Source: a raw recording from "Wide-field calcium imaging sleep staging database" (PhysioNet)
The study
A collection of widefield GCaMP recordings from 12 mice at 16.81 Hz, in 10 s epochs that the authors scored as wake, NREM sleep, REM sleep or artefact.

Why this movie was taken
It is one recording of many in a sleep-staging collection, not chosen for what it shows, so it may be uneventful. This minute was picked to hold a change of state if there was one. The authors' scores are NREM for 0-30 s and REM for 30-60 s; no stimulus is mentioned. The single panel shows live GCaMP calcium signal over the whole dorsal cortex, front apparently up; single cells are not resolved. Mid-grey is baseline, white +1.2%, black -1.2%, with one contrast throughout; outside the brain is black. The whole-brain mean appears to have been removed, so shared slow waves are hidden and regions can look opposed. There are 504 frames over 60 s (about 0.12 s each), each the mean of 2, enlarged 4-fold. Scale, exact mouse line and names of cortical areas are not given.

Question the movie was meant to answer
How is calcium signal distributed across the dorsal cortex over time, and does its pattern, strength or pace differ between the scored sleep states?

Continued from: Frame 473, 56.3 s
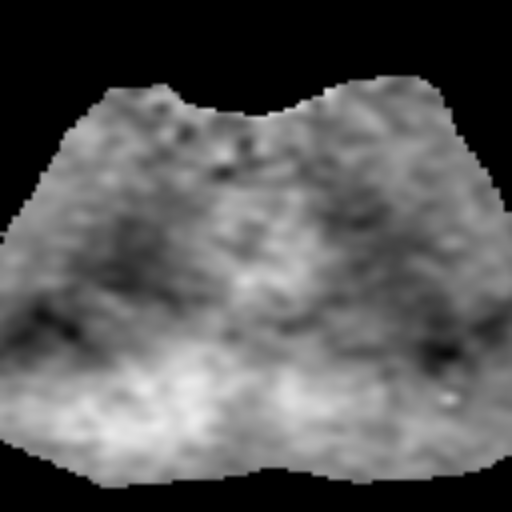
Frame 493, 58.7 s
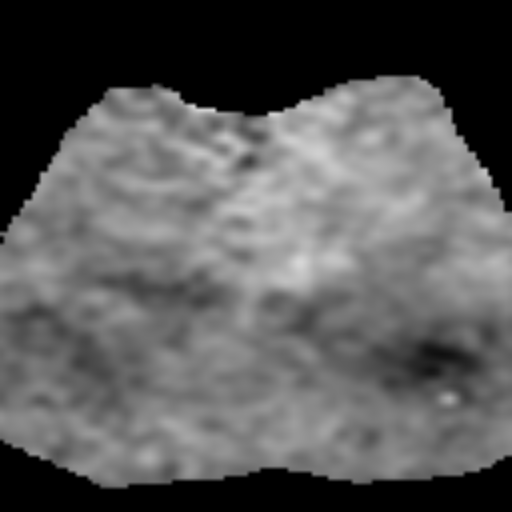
The cortex lets its posterior activity decline over about 2 s and then drop, as activity shifts forward, still in scored REM. Posterior cortex, probably visual and retrosplenial, dims on both sides from 56.7 s but is still above the mean at 57.9 s. It revives near 58.2 s, most beside the left midline, and reaches the mean only by 58.5-58.7 s. Drive to these populations is probably withdrawn progressively and then lost together, with GCaMP decay or blood volume smoothing the decline.

The oblique sensorimotor zones stay low through 57.5 s as the posterior fades, which strengthens the case for real relative quiet there. They then recover from the front backward: the left thins to a line by 58.7 s, while the right keeps a deep lateral focus, perhaps partly vascular.

Medial cortex stays active throughout and joins a broader right frontal and sensorimotor rise by 58.7 s. The posterior pattern has lasted about 11 s in all, far longer than the NREM pulses, and matches the retrosplenial and visual dominance described in mouse REM (PMC9653484). Its end while the epoch is still scored REM shows that it waxes and wanes within the state.

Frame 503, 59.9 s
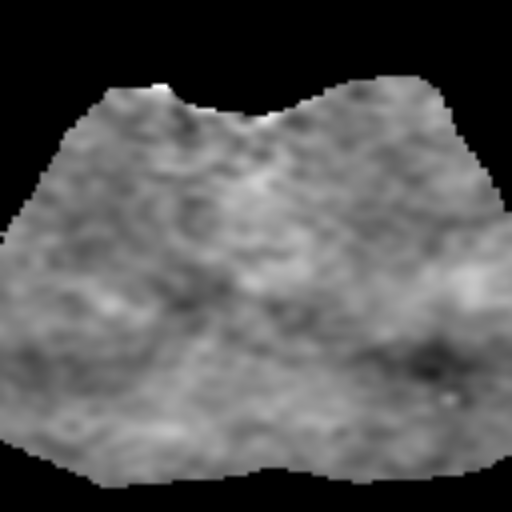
The cortex ends the minute by withdrawing its brief forward shift, still in scored REM. Frontal and medial sensorimotor activity is broadest at 59.0 s, including right frontal cortex, then falls back toward the mean by 59.3 s. By 59.5-59.6 s it is confined to a strip along and beside the midline, while frontal cortex on either side dims. Medial populations, perhaps secondary motor and cingulate, probably keep their drive longer, although sinus blood or a falling subtracted mean could also brighten the midline.

That strip weakens by 59.9 s, as a right lateral patch and a smaller left one, both probably somatosensory, rise modestly, and retrosplenial cortex drifts back above the mean. The left low zones weaken from 59.0 s but partly return laterally, while the right lateral focus lightens in place, as quiet tissue over a fixed vessel might.

The forward shift lasted well under a second and did not rebuild the strong imbalance of NREM. Across this minute brief motifs recur in both scored states, but their balance changes: strong sensorimotor bands over deep low zones, broken by frequent posterior pulses, dominate scored NREM, while later REM is flatter and slower, with posterior activity sustained for about 11 s.

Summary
The mouse dorsal cortex works as linked regional populations, probably paired across the hemispheres by callosal and thalamic connections and tuned by sleep-dependent neuromodulators. GCaMP shows which regions are active relative to the whole-brain mean.

Through scored NREM (0-30 s), frontal and sensorimotor cortex was more active than the cortex behind it. Brief posterior pulses, strongest on the left and probably visual, broke into this about twenty times, in runs about 0.6-1.2 s apart (for example 2.4, 3.6, 4.8 and 5.6 s). Frontal cortex fell at most pulses, as local up and down states trading places might look.

The imbalance outlasted the scored boundary by about half a second, then collapsed at 30.5-30.8 s. Alternation continued to about 37 s, and one strong imbalance returned at 37-41 s. From about 47 to 58.5 s posterior and then retrosplenial cortex stayed above the mean, peaking at 56.3 s, while the sensorimotor bands hovered at or below it. Activity moved briefly forward at 59.0 s.

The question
The movie answers it for this one transition: distribution, strength and pace all differ between the scored states, though they change gradually and overlap.

Pattern: averaged over each state, the sensorimotor bands fall from about 0.34% (left) and 0.46% (right) above the mean to about 0.1%, the left low zone rises from -0.63% to -0.20%, and retrosplenial cortex rises from about -0.29% to near the mean. The same posterior-over-frontal balance appears in the REM epochs of three other mice in the collection, though in two of them it was already present before REM. It matches published mouse imaging (PMC9653484).

Strength: regional contrast (spatial standard deviation) falls from 0.38% to 0.30%. Two other mice showed no such fall, so this is not a general mark of REM.

Pace: fluctuations at 0.5-1.5 Hz carry roughly half the power in REM. Posterior pulses drop from 6-8 per 10 s in NREM to 6, 4 and 1 in the three REM epochs. This band also weakens later in REM in the two other mice that pass from NREM to REM.

Mean subtraction still hides shared slow waves and can force front and back to look opposed. Slow shifts may be partly haemodynamic, and one transition scored in 10 s epochs cannot time the switch.

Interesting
1. Left posterior cortex pulses repeatedly, and the right usually follows in the same frames at a little under half the amplitude (correlation about 0.8 in both states). This looks like a shared event with unequal strength rather than a one-sided circuit. I am confident of the timing, less so that the asymmetry is neuronal. Mapping GCaMP expression and recording both sides electrically would test it.

2. The fine branching pattern of the low zones hardly changes through NREM, as vessels would predict, despite the fast pulses. It weakens at 30-33 s. In REM the left pattern then reverses as its territory rises above the mean (46-51 s), and different lines appear by 52 s. Slow arteriole dilation in REM (PMC7758068) over quiet tissue is a plausible mixture. Reflectance imaging, a calcium-insensitive fluorophore and the signal before mean subtraction could separate them.

3. Posterior activity changes from pulses of about half a second in NREM to about 11 s of sustained activity late in REM. That could reflect steady cholinergic or brainstem drive replacing local up states. My confidence in the change is good, in its cause low. Many REM bouts aligned to EEG theta, muscle tone and eye movements would show whether it recurs.

